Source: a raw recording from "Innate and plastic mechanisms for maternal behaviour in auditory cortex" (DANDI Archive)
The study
The authors image calcium in excitatory or inhibitory neurons of the auditory cortex of female mice while playing pure tones, recorded pup calls, or calls morphed in tempo. They ask how much of the cortex's sensitivity to pup distress calls is innate, and how experience with pups and oxytocin shape it.

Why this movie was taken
It is one of many recordings made to compare cortical responses across stages of maternal experience. Mouse NV41 (C57BL/6) is a virgin female co-housed with a mother and litter, tested for retrieval every 12 hours and imaged here when she had just begun to retrieve pups. Pure tones in half-octave steps were played; sound times are not stored. One grey panel shows in vivo two-photon imaging of a calcium indicator (not named) in inhibitory neurons; cells brighten as calcium rises with firing. The clip is an excerpt (raw frames 893-1126 of 1450), 230 frames about 0.26 s apart, 58.62 s in all. A running mean of 5 frames (1.3 s) and slight spatial smoothing blur fast events; fine flicker is photon noise. Contrast is fixed; motion and bleaching are uncorrected. Scale is not recorded; the view may be rotated or mirrored. Nobody chose the clip for what it shows, so it may be uneventful.

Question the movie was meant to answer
Do inhibitory neurons in auditory cortex change their calcium signal while tones are played at this stage, and if so, which cells and when?

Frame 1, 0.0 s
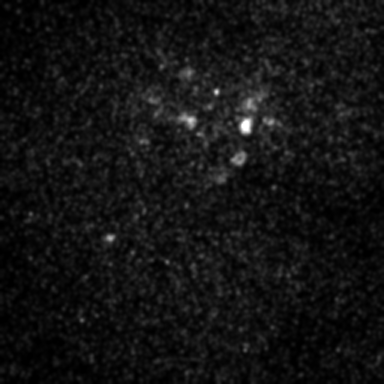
The movie films inhibitory (GABA-releasing) neurons in the auditory cortex of a virgin female mouse that has lived with a mother and litter and has just begun retrieving pups. In other work, these cells receive sound-driven input from thalamus and neighbouring excitatory neurons, and their inhibition sharpens tuning and timing; pairing pup calls with oxytocin can weaken that inhibition for a while. When such a neuron fires, calcium enters through voltage-gated channels and the indicator brightens, decaying more slowly than the spikes. The tones here probe which cells respond, though without sound times no rise can be tied to a particular tone.

At the start, indicator signal is confined to a loose cluster of cells plus one isolated spot, as expected for a sparse cell class, perhaps with patchy expression. One soma is a ring around a dark centre, so its indicator fills the cytoplasm and is kept out of the nucleus, a sign of a healthy cell. Its neighbour is much brighter and filled in; it may be firing, or may simply hold more indicator or more resting calcium. Dimmer patches are probably somata at rest or slightly out of focus, and the smallest spots probably processes. One frame cannot separate activity from baseline.

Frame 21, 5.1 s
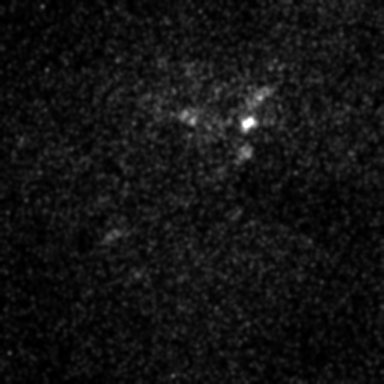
No inhibitory neuron shows a convincing firing-related calcium rise in these five seconds. The brightest cell stays bright, but its core sits at the display maximum, so neither a slow decay nor a further rise could be seen there; steady firing, high resting calcium and plentiful indicator all remain possible. The pair of patches beside it separates for a while into what are probably two somata, while a faint patch on its other side fades by about 2 s. Such small, opposite changes fit slight shifts in focal depth at least as well as firing.

At the end the brain itself probably moves, perhaps because the mouse shifts: the bright cell, the ring-shaped cell and the distant isolated spot are displaced in the same direction and smear, while the compact small spot drops out of view. Dimming at this moment is therefore not evidence that neurons were silenced, and no tone response can be claimed here.

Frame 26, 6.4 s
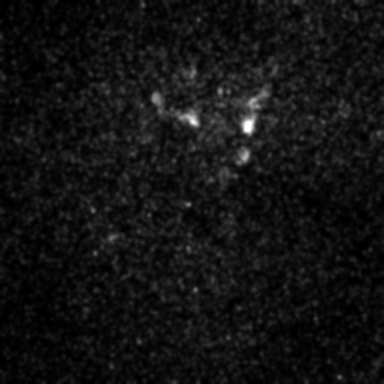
The tissue is probably settling back after the movement, and one inhibitory neuron now gives a first hint of firing. From about 5.9 s a compact soma emerges at the far side of the cluster from the brightest cell, in the same place as a dim patch visible since the start, and by 6.4 s it is roughly three times brighter than that resting level. The patch between them sharpens and brightens too, with a thin extension, probably a process, reaching toward the emerging soma. Shared calcium entry during firing could produce both gains.

Refocusing could also look like this. The brightest cell and the soma beside it shift slightly in the same direction, the distant isolated spot dims, and the tiny spot lost during the movement begins to return in its own place. The frame averaging would stretch even a sudden return into focus over about a second, so the gradual rise does not favour firing. No tone response can be assigned yet.

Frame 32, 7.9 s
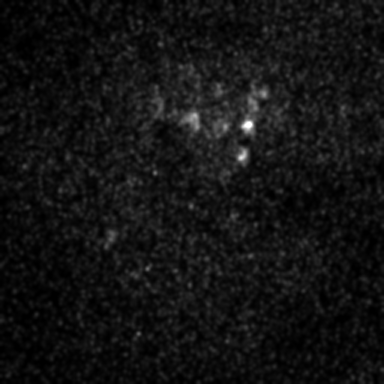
The far soma of the cluster is a fair candidate for a brief burst of firing. It peaks between about 6.7 and 7.4 s at some three times its resting level, the patch beside it peaks near 7.1 s, and both fall by 7.9 s, as calcium cleared after a burst would. In four other tone recordings from this dataset the tissue brightens on a shared 5.1 s beat, probably the tone schedule, and 6.9 s falls on that beat, so a tone response is possible.

Movement keeps this uncertain. The tissue begins another large drift at about the time the far soma fades, and the cells around it change shape: the patch beside it broadens into a triangle, a faint soma with a darker centre comes into view from about 7 s between that patch and the brightest cell, the brightest cell shrinks to a compact spot, and the soma beside it narrows and sharpens. Such mixed gains and losses are what a new optical section through the same cells would give.

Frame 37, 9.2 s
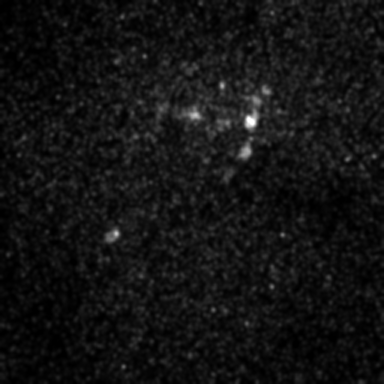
The inhibitory neurons are probably still settling back into the imaging plane, and none shows a clear firing response. The isolated cell gives the largest gain: faint at 7.9 s, it brightens and becomes compact by about 8.7-9.0 s, then holds. A calcium rise from firing could do this. However, this cell dimmed during the earlier displacement, and it now recovers while it, the brightest cell and the soma beside that cell all shift slightly in the same direction, so refocusing is the simpler reading.

Cell outlines change too, which calcium alone would not explain. The triangular patch condenses into a small bright core with a faint extension, probably a process, and the dark-centred soma beside it loses its outline. The brightest cell broadens toward the dim patches next to it, while a faint process-like streak appears beyond its neighbouring soma. A tiny spot between the triangular patch and those dim patches sharpens, perhaps a process entering focus. Steady brightness in the isolated cell once positions settle would further favour refocusing, though sustained firing would remain possible.

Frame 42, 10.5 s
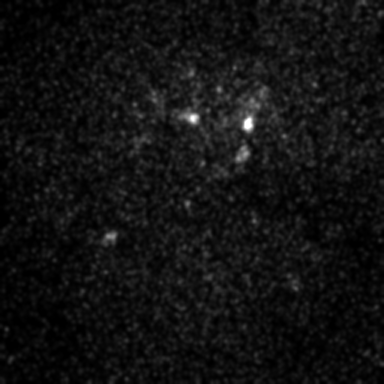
The inhibitory neurons are still drifting slowly through the imaging plane, but one is now a candidate for a calcium rise. The core of the formerly triangular patch stays modest until about 9.7 s, then brightens and rounds up by 10.5 s, keeping its faint extension. Firing could do this, with calcium filling the soma. A soma sliding into focus would also become brighter and more compact, and this core, the brightest cell, its neighbouring soma and the isolated cell all shift slightly the same way.

The isolated cell dims gradually instead of holding the level it reached by 9.0 s. That could be calcium clearing after a brief burst, but with positions unsettled my steadiness test cannot decide. The two dim patches beside the brightest cell blur into a faint streak while that cell narrows but stays bright, which fits a changing optical section better than coordinated firing. No tone response can be assigned.

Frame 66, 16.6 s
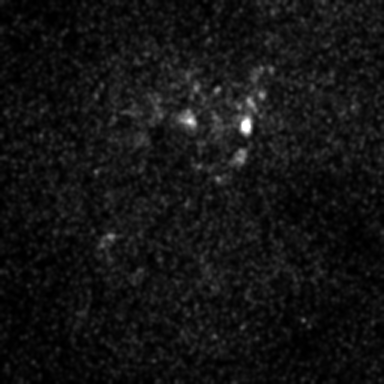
The inhibitory neurons hold steadier until about 13 s and then drift again, and none shows a clear firing response. The candidate, the core of the formerly triangular patch, peaks near 11 s, falls to about half by 12 s, and recovers by 13 s as part of a broader, two-lobed soma, or two touching somata. The quick fall would fit calcium clearing after a brief burst, but the change of outline favours a new optical section.

The soma beside the brightest cell shows a dark centre again at 11.5 s and 14.6-15.6 s, so the plane probably crosses its nucleus once more. The two dim patches re-form by 11.5 s, showing their earlier blurring was not lasting loss of activity. The brightest cell stays bright, though its core is at the display maximum and small changes there would be hidden.

A tiny spot above the cluster's middle sharpens around 14.6-15.6 s, then dims, a weak candidate for calcium in a process. By 16.6 s the cells shift together and the dim patches break into small spots, so the plane is probably moving again.

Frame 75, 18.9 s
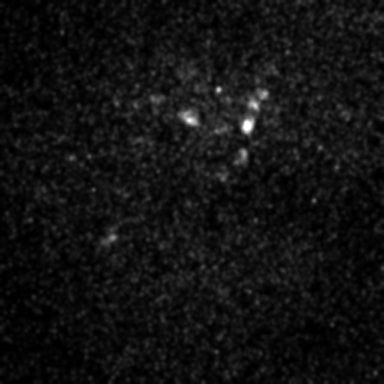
The inhibitory network probably responds to a tone here. Between about 16.6 and 17.9 s the diffuse signal between the cells rises by about 13%, and several compact structures rise with it: the isolated cell roughly doubles, one of two tiny spots above the cluster's middle appears almost from nothing, and the two-lobed soma and a faint patch beside the brightest cell gain modestly. Most fade by about 18.4 s, as calcium clearing would. Such diffuse signal probably comes from dendrites and axons too fine to resolve; in striatal cholinergic interneurons it reports collective firing (PMC6338468). The peak near 17.2-17.4 s falls on the 5.1 s beat on which the tissue brightens in four other tone recordings from this dataset, although the tone itself is unknown.

Drift remains a partial alternative, because the cells slide sideways now, the isolated cell changes from two small spots to a streak, and the soma beside the brightest cell turns from a patch into a crescent around its probable nucleus. But the tissue sat in nearly the same sideways position during the first 4.6 s, when neither the tiny spot nor the isolated cell was this bright. The second tiny spot sharpens and the two dim patches condense only later, by 18.9 s, which fits refocusing better.

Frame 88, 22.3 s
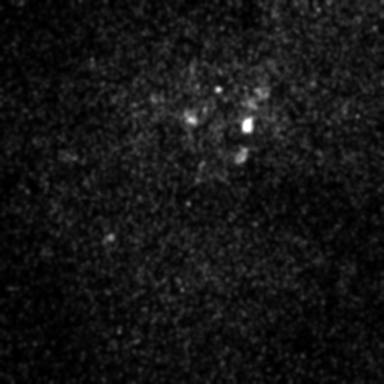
A second field-wide calcium rise builds in the inhibitory network. From about 21 s the diffuse signal between the cells climbs, reaching about 18% above its earlier level at 22.3 s, strongest in the tissue beyond the pair of small somata or processes. Positions are steady and parts of the field barely change, so neither sideways movement nor a uniform change of light explains it. Its timing fits the 5.1 s beat shared by other tone recordings, so it is probably a tone-evoked response of fine dendrites and axons, or of somata outside the plane.

The visible somata do not join clearly. The two small somata or processes beside the brightest cell fade and blur together from about 20.0 s, and the two-lobed soma dims after 21.2 s. Slower firing could do this, but slight refocusing is as likely, since the soma on the brightest cell's other side turns from a crescent into a fuller patch and the isolated cell shrinks from a streak to a spot. The tiny spot stays sharp, so any depth change is probably slight. The response may therefore belong mostly to cells not resolved here, or tuned differently from those that are.

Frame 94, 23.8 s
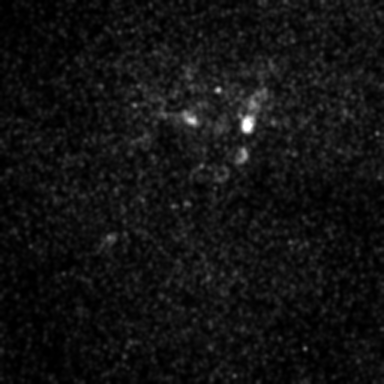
The field-wide calcium rise decays, its diffuse signal falling to half by about 23.0 s and near its earlier level by 23.8 s, about as fast as calcium clearing through this averaging would allow. The farther of the two small somata or processes rises modestly just after the peak, near 22.5-23.0 s, then eases, so it may share the response. The two-lobed soma also brightens slightly by about 23.0 s, lengthens, and gains a faint process on its outer side.

A slight depth change probably adds to this. Beyond the soma beside the brightest cell, vague texture resolves from about 23.3 s into one fairly clear ring and a fainter, incomplete one, as expected when the plane crosses cytoplasm around an indicator-free nucleus. A calcium rise could also make resting cells visible, but these rings sharpen while the diffuse signal is falling, and the soma beside the brightest cell regains its dark centre by 23.8 s. The two small somata or processes separate around 22.8 s, then merge into a streak, while the isolated cell dims and spreads.

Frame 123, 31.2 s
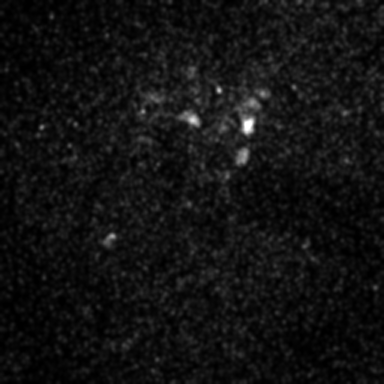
Most inhibitory neurons change little over these seven seconds, but the farther of the two small somata or processes beside the brightest cell brightens nearly threefold from about 25 s, peaks near 26.1-26.6 s, and falls back by 27.6 s. A brief burst of firing could do this. It comes about a second ahead of the 5.1 s beat shared by other tone recordings, so it is not good evidence of a tone response.

Depth change remains a real alternative, because its nearer partner dims as it peaks and recovers afterwards, and the tiny spot dims from about 25.6 to 26.6 s and recovers by 27.6 s while the tissue drifts slowly sideways. The two dim rings beyond the soma next to the brightest cell are gone by 25.1 s, and only fragments reappear near 26.4 and 29.9 s, so the fainter ring now looks less certain to be a soma. Both small somata or processes are distinct by 31.2 s. The isolated cell becomes more compact by 26.4 s and stays visible with small fluctuations, favouring refocusing over a brief burst. The brightest cell stays high.

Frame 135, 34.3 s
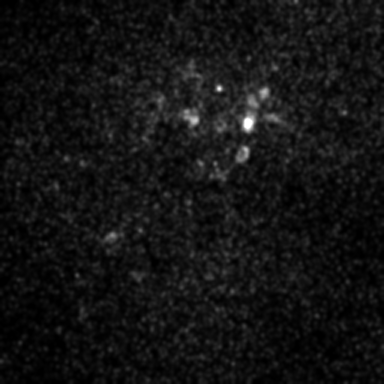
The inhibitory neurons are probably being cut at a slightly different depth again, with no clear firing response. The soma beside the brightest cell shows this best: its filled patch opens from about 32.3 s into a ring, clear by 34.3 s, as the plane crosses its indicator-free nucleus. Meanwhile the two-lobed soma loses its wedge shape, and all the main cells shift slightly the same way.

A thin streak, probably a process, appears on the brightest cell's outer side from 33.8 s, while the farther of the two small somata or processes becomes brighter and more compact. By 34.3 s the diffuse signal between the cells has also risen by nearly a tenth. Calcium entering all of these during shared firing is possible, but the peak falls well off the 5.1 s beat of other tone recordings, so if it is activity it is probably spontaneous. The fragments that reappear beyond the ring-shaped soma fit a new optical section better. The brightest cell's core remains at the display maximum, so a further rise there could be hidden.

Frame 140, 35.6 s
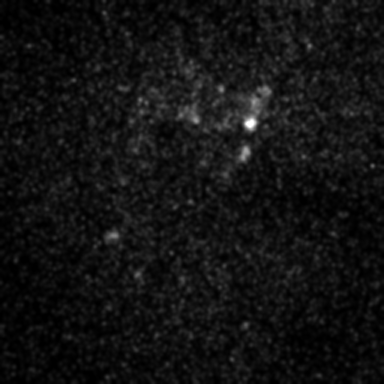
The inhibitory neurons are probably sliding to another depth, so the loss of signal across most of the cluster is not good evidence that they stopped firing together. The tiny spot fades steadily from 34.6 s, the two-lobed soma spreads into a dim haze by 35.1 s, and the ring-shaped soma closes into a narrower, filled patch, as if the plane has left its nucleus. The two small somata or processes dim and blur together, and by 35.6 s the main cells sit slightly displaced in the same direction.

The streak beside the brightest cell looks forked at 34.6-34.8 s, which strengthens the reading that it is a process, perhaps a branching dendrite of that cell, then vanishes by 35.3 s. Calcium clearing from it after firing would also fit, but the change in soma outlines favours refocusing. The isolated cell persists and becomes slightly more compact, so the signal loss is not uniform. No tone response can be assigned.

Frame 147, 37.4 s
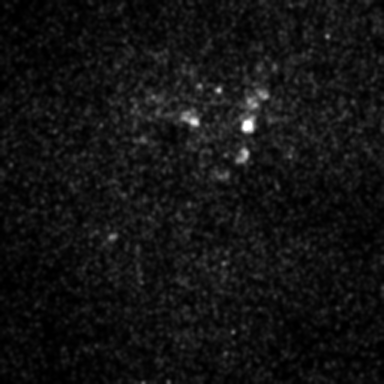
The inhibitory neurons are probably returning to their earlier depth, which supports the view that the preceding loss of signal was not shared silencing. Recovery spreads across the cluster over about a second: the two small somata or processes beside the brightest cell separate by 36.3 s, its other neighbour reopens into a crescent around a dark centre by 36.9 s, and a dim arc reappears beyond that soma. These outlines fit the plane crossing cytoplasm around nuclei again, and the whole cluster shifts slightly the same way.

The two-lobed soma gains most, turning from haze at 36.1 s into two distinct lobes, the inner one brightest at 37.4 s. Calcium entry from shared input could add to this, since both tiny spots sharpen by the end, the diffuse signal edges up, and 37.4 s lies close to the 5.1 s beat of other tone recordings. However, the isolated cell shrinks and dims to roughly half, and the sharper outlines favour refocusing.

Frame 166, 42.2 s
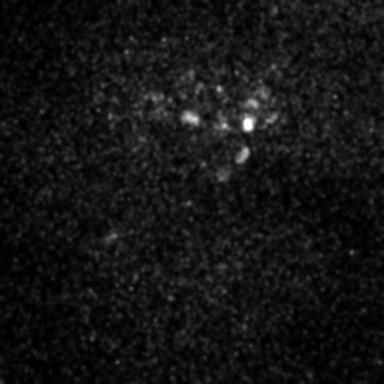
The inhibitory network probably begins a third shared calcium rise at the end of this interval. From about 41.2 s a patch emerges between the brightest cell and the two-lobed soma, roughly where a dark-centred soma appeared near 7 s, and a streak reappears on the brightest cell's outer side; both gain several-fold by 42.2 s. The diffuse signal between the cells climbs over the same second. Sideways positions are steady, and neither structure was this bright most other times the tissue sat in the same place, so firing now explains these gains better than drift. The rise is approaching the 5.1 s beat shared by other tone recordings.

Earlier changes are harder to read. The two-lobed soma's inner lobe fades by 38.9 s and recovers by 40.7 s, the farther small soma or process brightens briefly near 37.9 s, and the soma beside the brightest cell goes from partly filled to a ring at 39.9 s, then to a narrow filled shape, so some depth change continues. The tiny spot dims after 38.1 s while the isolated cell spreads and fades.

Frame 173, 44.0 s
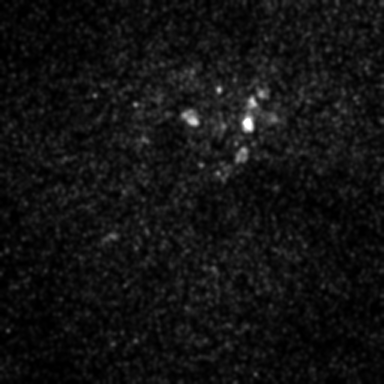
The shared calcium rise in the inhibitory network peaks and clears. The diffuse signal between the cells reaches about 17% above its earlier level at 42.5-42.8 s and is nearly back by 43.8 s. The patch between the brightest cell and the two-lobed soma peaks with it, at about four times its usual level, and has faded to a trace by 44.0 s; the streak on the brightest cell's outer side lags slightly, peaking near 43.5 s. The timing falls on the 5.1 s beat shared by other tone recordings and positions are steady, so this is the best candidate in the clip so far for a tone-evoked response of inhibitory somata together with their unresolved dendrites and axons.

Small depth changes still blur the picture. The soma beside the brightest cell goes from a narrow filled shape to a broader, dimmer one with a hint of a dark centre, and the streak widens into a soft patch by 43.0 s, so it may be an out-of-focus soma rather than a process. The nearer of the two small somata or processes brightens and the tiny spot sharpens from about 43.5 s, after the shared peak.

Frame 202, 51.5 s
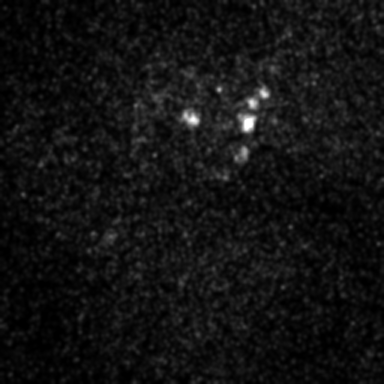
The inhibitory neurons hold their positions for most of these seven seconds, and the farther of the two small somata or processes beside the brightest cell becomes a modest candidate for firing. It is strong at 45.3 s, faint by 46.6-47.6 s, strong again at 48.3-48.9 s, weaker near 50 s, and strong at 51.5 s. Steady sideways positions make repeated calcium rises more plausible than before, though the soma on the brightest cell's other side alternates between a crescent and a fuller patch, so small depth shifts still contribute. Only the middle rise falls near the 5.1 s beat of other tone recordings, so this cell is not clearly following the tones.

The diffuse signal between the cells does rise on that beat, by about 9% near 48.1 s, but a rise this size has also occurred off the beat, so it is weak evidence. At 48.9 and 51.5 s the brightest cell also gains a dim shoulder, perhaps a process or adjoining cell. By 51.5 s the two-lobed soma is brighter with a dark notch, while the isolated cell is faint and spread, opposite states that argue against one shared response. The soft patch on the brightest cell's outer side has largely gone by 45.3 s, leaving its identity open.

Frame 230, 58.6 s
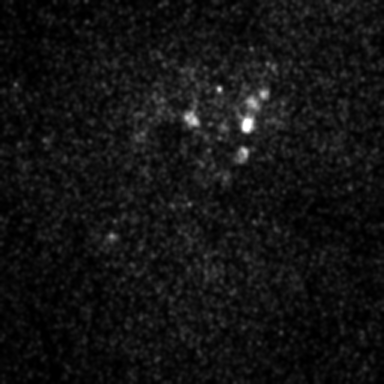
The farther small soma or process beside the brightest cell gives the clearest single-cell candidate for firing in the clip. It climbs over several seconds to a round, display-saturating peak near 55.0-55.5 s, more than twice its level at 50 s, stays strong at 56.3 s, and falls back by 58.6 s. Positions are steady, and it was never this bright at other times when the tissue sat in the same place. Its partner and the soma on the brightest cell's other side do not follow, so a broad refocusing is unlikely, though that soma's change from a fuller patch at 55.0 s to a ring at 56.3 s shows that some depth shift continues. The peak lies midway between beats of the probable tone schedule, so the cell is more likely firing spontaneously, or in a slow bout, than answering one tone.

The two-lobed soma loses its notch and some brightness, while the isolated cell condenses into a small spot only at 58.6 s, as the tiny spot sharpens. A dim patch beyond the brightest cell returns briefly near 55 s. The diffuse signal rises a little near 54 s, off the beat, and again near 58 s, on it. Across the clip, tone-evoked inhibition is therefore probable in the diffuse signal and a few structures, but it needs sound times and motion correction to confirm.

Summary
Inhibitory neurons in auditory cortex release GABA and, in other work, sharpen responses to sound. When they fire, calcium enters and the indicator brightens, fading more slowly than the spikes. In this newly retrieving female, signal comes from a loose cluster of cells, one isolated cell, and a diffuse haze that is probably unresolved dendrites and axons.

Around 5 s the tissue probably moves, and outlines keep changing until about 10 s; a soma at the cluster's edge brightens briefly near 7 s. The diffuse signal then rises across much of the field three times, by about 13-18%, near 17.3, 22.3 and 42.7 s. The first rise includes the isolated cell and a tiny spot, the third a patch and a streak beside the brightest cell. The cluster dims with displacement near 35 s and recovers by 37.4 s. A small soma or process near the brightest cell rises repeatedly from 45 s and peaks near 55.5 s. Ring and filled outlines alternate, so shifting depth adds to many smaller changes.

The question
Probably yes, for some of the inhibitory network. Sound times are missing, but four other tone recordings from this dataset, one from this mouse, brighten on a common beat of 5.1 s. The three largest diffuse rises here fall on it, as do the peaks of the edge soma near 7 s, the tiny spot and isolated cell near 17.5 s, and the patch near 42.7 s. Steady positions make the 42.7 s response the most convincing; movement makes the one near 7 s the least. Several beats bring no clear rise, as expected if only some tones suit these cells, and smaller rises also occur off the beat, for example near 34.3 and 54 s. The tone schedule is inferred, so neither tone nor tuning can be named, and nothing here shows an effect of maternal experience.

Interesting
1. At 22.3 s the diffuse signal rises while the visible somata barely join. In striatal cholinergic interneurons, such signal reports the collective firing of many cells through their dendrites and axons (PMC6338468), so the response here may belong to inhibitory neurons outside the plane. The rise is clear, its source is a guess. Imaging several depths with sound times would test this.

2. The farther small soma or process beside the brightest neuron climbs to more than twice its level between 50 and 55.5 s while its neighbours do not follow, at a time off the beat. This could be a spontaneous bout of firing. Confidence is moderate. A calcium-insensitive second label and motion correction would separate firing from depth shifts.

3. The brightest neuron stays bright and filled, without the dark nucleus its neighbour shows, but its core is at the display maximum, which hides both a nucleus and any further rise. It may fire steadily, hold high resting calcium, or carry so much indicator that it enters the nucleus, a state linked to weaker responses (PMC9699699). Lower gain, a depth stack and cell-attached recording would test this.

4. Visible cells cluster in this mouse, also in its two other recordings, while another mouse shows somata spread across the field. Patchy expression is a likely reason, a guess that staining the same tissue for inhibitory-neuron markers would test.

